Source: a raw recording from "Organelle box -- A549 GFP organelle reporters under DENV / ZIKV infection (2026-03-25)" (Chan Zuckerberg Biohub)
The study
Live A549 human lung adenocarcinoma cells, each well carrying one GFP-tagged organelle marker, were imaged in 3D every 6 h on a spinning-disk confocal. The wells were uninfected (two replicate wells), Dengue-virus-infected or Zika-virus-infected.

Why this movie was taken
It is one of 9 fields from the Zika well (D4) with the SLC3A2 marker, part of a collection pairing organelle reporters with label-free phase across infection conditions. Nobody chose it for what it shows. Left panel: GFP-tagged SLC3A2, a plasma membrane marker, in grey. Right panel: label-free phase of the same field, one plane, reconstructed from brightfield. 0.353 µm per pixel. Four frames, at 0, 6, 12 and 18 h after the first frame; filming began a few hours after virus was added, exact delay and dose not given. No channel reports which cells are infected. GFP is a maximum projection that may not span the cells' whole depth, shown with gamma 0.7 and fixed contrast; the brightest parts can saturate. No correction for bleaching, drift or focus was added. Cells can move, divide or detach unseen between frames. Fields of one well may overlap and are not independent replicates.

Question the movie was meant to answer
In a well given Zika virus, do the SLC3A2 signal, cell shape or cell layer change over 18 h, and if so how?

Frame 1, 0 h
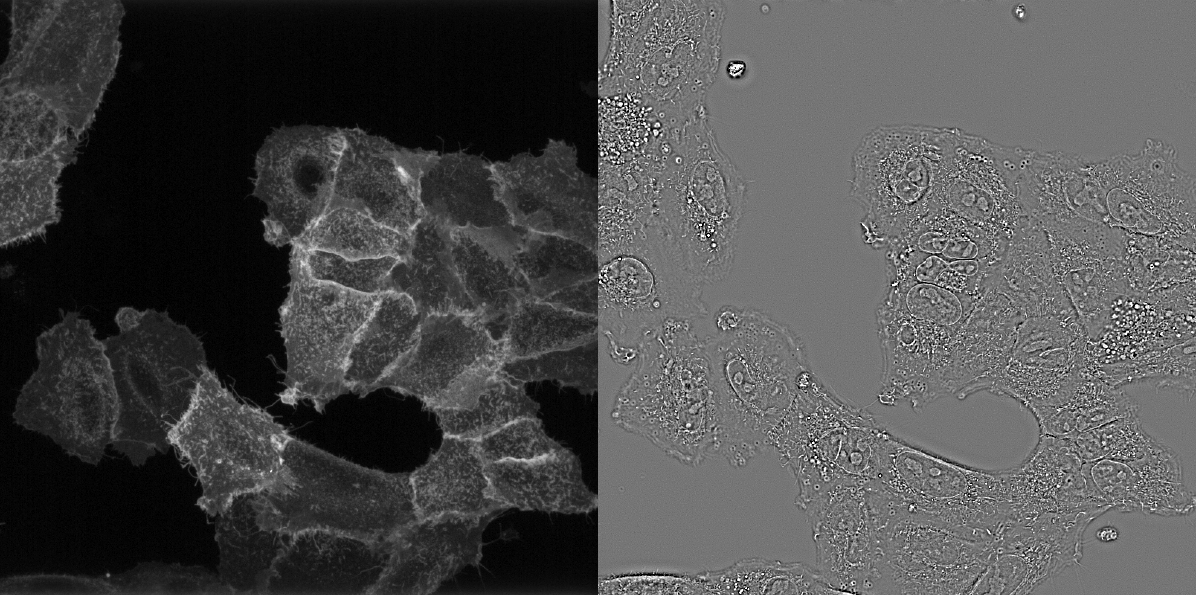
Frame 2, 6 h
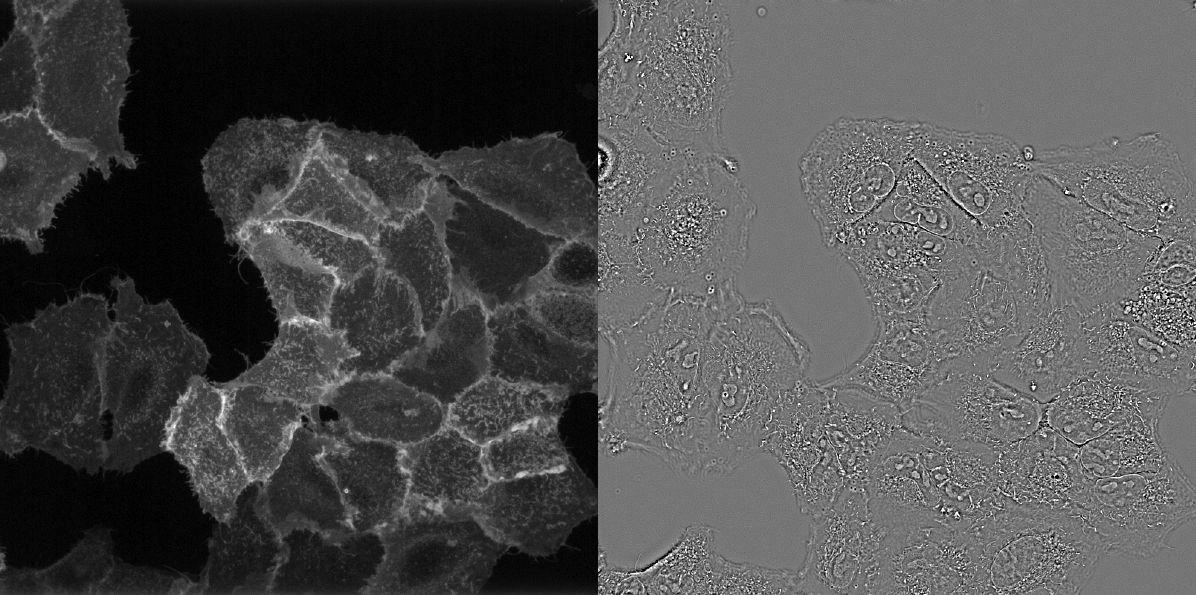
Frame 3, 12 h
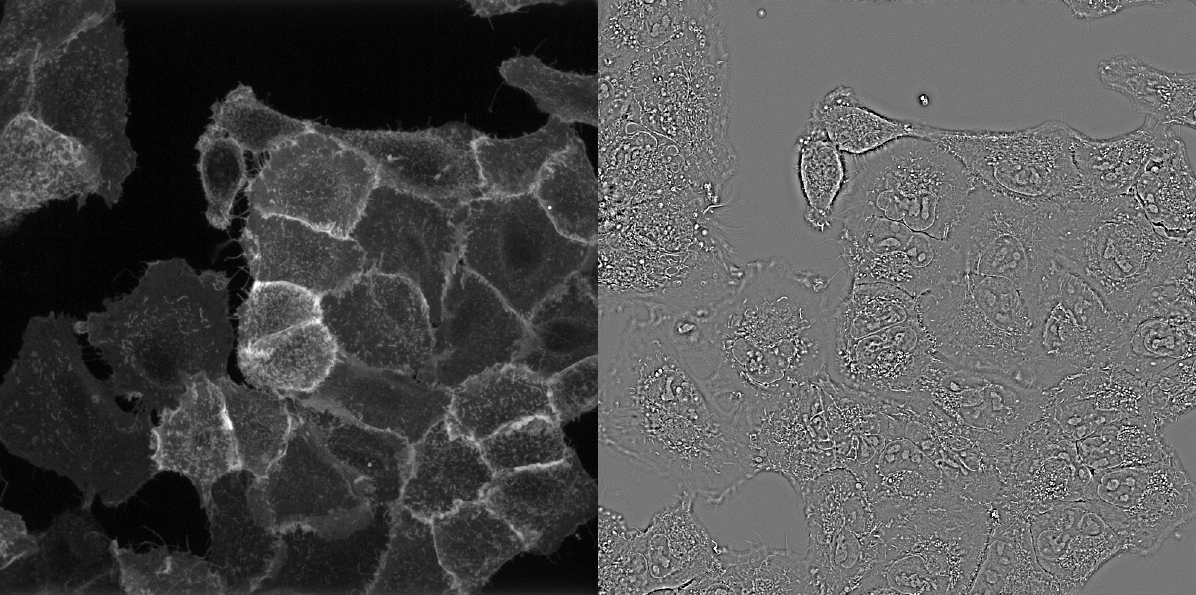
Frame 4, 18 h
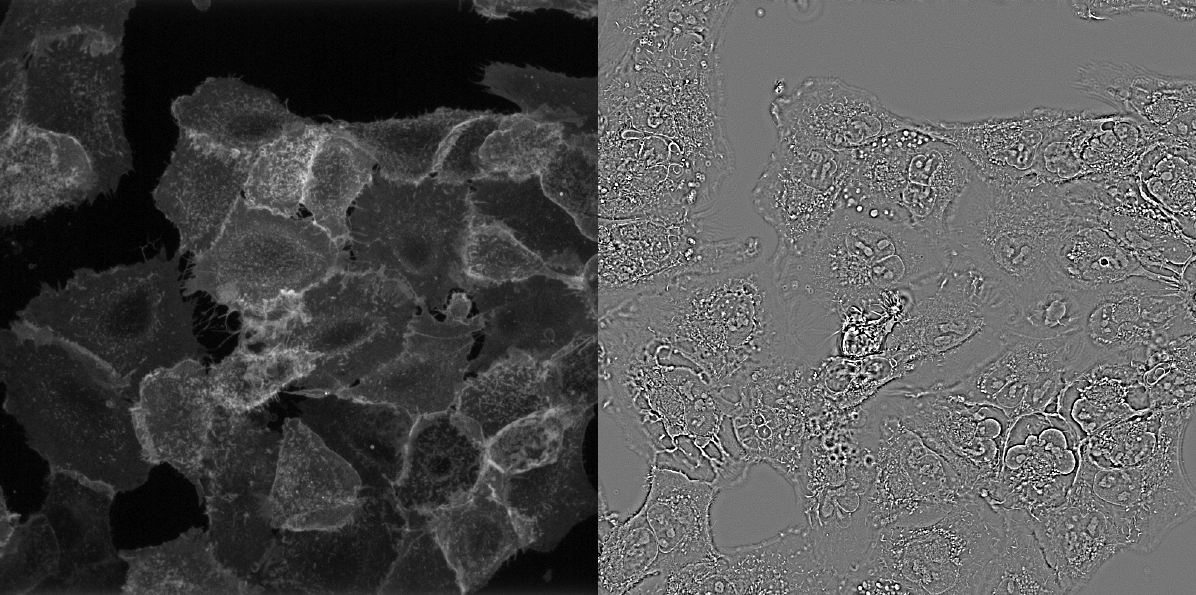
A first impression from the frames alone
Large clear spaces open inside adherent cells, leaving a scalloped organelle core with no SLC3A2 rim. At 18 h the phase view shows smooth, organelle-free spaces between the cell border and a lobed core of nucleus and organelles. SLC3A2 still marks the outer border, but no matching SLC3A2 line is visible on the inner walls. If the spaces are membrane-bound, their membrane is therefore probably not recent plasma membrane, which argues weakly against macropinosomes and fits swollen ER or another internal compartment. ER-derived vacuoles are known from Zika infection. The notes report similar spaces in two other fields of this well and none in three uninfected fields. The cells keep their contacts, so this is not simple rounding or detachment.

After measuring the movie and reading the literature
Clear spaces appear in cells given Zika virus
After 18 hours of filming, all 3 fields opened from one Zika well, and none of 3 comparison fields, had some still-attached lung cells with large empty-looking spaces beside the nucleus; this resembles the vacuole swelling already described for Zika virus, but whether these spaces are closed vacuoles, what they are made from and whether the virus caused them were not tested.

Four tests that this claim needs could not be run on these files: z-stacks for a closed wall, an ER marker, viral antigen in the affected cells, and a second Zika well. What follows is therefore a description with a likely, untested explanation.

In 3 of 3 fields opened from the Zika well, and 0 of 3 comparison fields (1 Dengue, 2 uninfected), some attached A549 cells at 18 h have smooth, organelle-free spaces between the cell border and a compact core. By tile this is 8 of 12 for Zika, 0 of 4 for Dengue and 0 of 8 for uninfected, with one ambiguous tile in each group. In Zika fields clear cases rise from 0 of 12 at 0 h to 3 of 12 at 12 h, all in the main field. Scoring was only partly blind and tiles are not independent. An automatic dark-area count spoke against a simple signature: uninfected fields at 0 h reached the level of two Zika fields at 18 h.

The core is largely a lobed nucleus, judged from nucleolus-like bodies. SLC3A2 forms a ridge on 2 of 2 outer borders and 0 of 5 inner walls. This is weaker evidence than it looks. Against shifted contours it excludes only rims of roughly 40-60% of a lateral border, a vacuole wall may have half the membrane of a border, and nuclear envelope should have no rim at all. In the one space measured, GFP is well above cell-free background (65 against 4.2), so it is not an open hole.

Could the data format have made this? The spaces are in the phase plane itself, with stable background and under 1% clipping, so display scaling did not create them. But the maximum projection can hide a weak rim, and one phase plane can make an overhang or thinned margin look like a closed space.

The likeliest explanation is internal, probably ER-derived, vacuoles (about 55%; ER about 45%). Septa in one cell favour vacuoles. Retraction or overlap (18%), plasma-membrane vacuoles (17%) and endolysosomes (10%) remain. Infection and viral cause are not shown, since no channel reports infection and there is one Zika well.

The nearest paper opened is a review, PMC6971992, describing ER-derived vacuoles and paraptosis-like death in Zika-infected cells after Monel et al. 2017, which I could not open. Similar vacuoles are reported in myoblasts and neural progenitors. What is left as new is small: a live, label-free view in A549 and lobed nuclei beside the spaces, which were not counted.

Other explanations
1) Macropinosomes or other plasma-membrane vacuoles (about 17%). For: phase-clear spaces; methuosis reported in drug-treated A549 (PMC9267113, abstract). Against: no ridge on 5 of 5 inner walls, but a single-membrane rim near half a lateral border is close to the detection limit.
2) Swollen endolysosomes (about 10%). Untested; an SLC3A2-poor wall fits equally.
3) No vacuole: organelles and nucleus drawn back from a thin margin, or a neighbour's lamella overlapping (about 18%). For: single phase plane; membrane covers the space; smooth GFP lamella beside cell A; inner boundary largely nuclear. Against: septate compartments in one cell; dome-like GFP cap over the ZIKV_7 spaces.
4) Open intercellular gap: rejected for the one space measured (65 versus 4.2); plausible for the ambiguous Dengue tile, which has dark GFP holes.
As to cause, a separate question: a stress or handling effect specific to well D4 cannot be separated from virus, because there is one Zika well and no infection channel. The ambiguous uninfected rounded pair probably shows nuclei, not spaces, but this was judged by eye.

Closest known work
Nearest opened: PMC6971992, review (passages): citing Monel et al. 2017, time-lapse and EM show extensive ER-derived vacuoles in Zika-infected cells, leading to paraptosis-like death. Same: large cytoplasmic vacuoles in Zika-exposed cells. Differs: ER origin and infection were established there, not here; no A549, SLC3A2 or label-free phase in the passages read.
PMC5470047 (Monel et al.; tried, not in the open collection; not read). PMC9555206 names its cells as HeLa, foreskin fibroblasts and astrocytes.
PMC7508361 (passages): paraptosis-like vacuolization and nuclear alterations in Zika-infected myoblasts at 48 h. Different cell and method; nuclear change also mentioned.
PMC9555206 (passages): membrane-delimited vacuoles in Zika-infected neural progenitors at 9 and 16 h, more at 72 h, by EM.
PMC9431523 (passages): A549 with Zika MR766; impedance falls from about 24 h with rounding. Same cell; no vacuoles in passages returned.
PMC13517270, PMC10754076 (passages): perinuclear Zika replication compartments; no large clear vacuoles in passages read.
PMC13288479 (passages): asymmetric replication vesicles in A549; no matching vacuoles in passages returned.
PMC9267113 (abstract only): macropinosome-derived vacuoles in drug-treated A549.
LEFT AS NEW: at most the label-free view in live A549 and the lobed nuclei beside the spaces.

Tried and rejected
Automatic dark-area and bright-ridge counts over 24 frames failed to separate conditions and count against a simple field-wide signature; values are given in the observation details. First rim profile used coordinates about 2% off because the displayed picture had been downscaled; it gave inner wall A +1.1 and outer +51.6; the corrected repeat gave -12.2 and +59.6. GFP in the septate spaces (44-108) also used hand-read coordinates and is not relied on. My first draft said a rim of 25-30% of a border would be missed; against the shifted-contour scatter the limit is nearer 40-60%, so the macropinosome rival was raised. Open gap rejected for one measured space. The tile scoring missed a ZIKV_7 cell cut by a tile edge. Searches on SLC3A2/macropinocytosis, nuclear lobing and A549 with Zika gave no closer match.

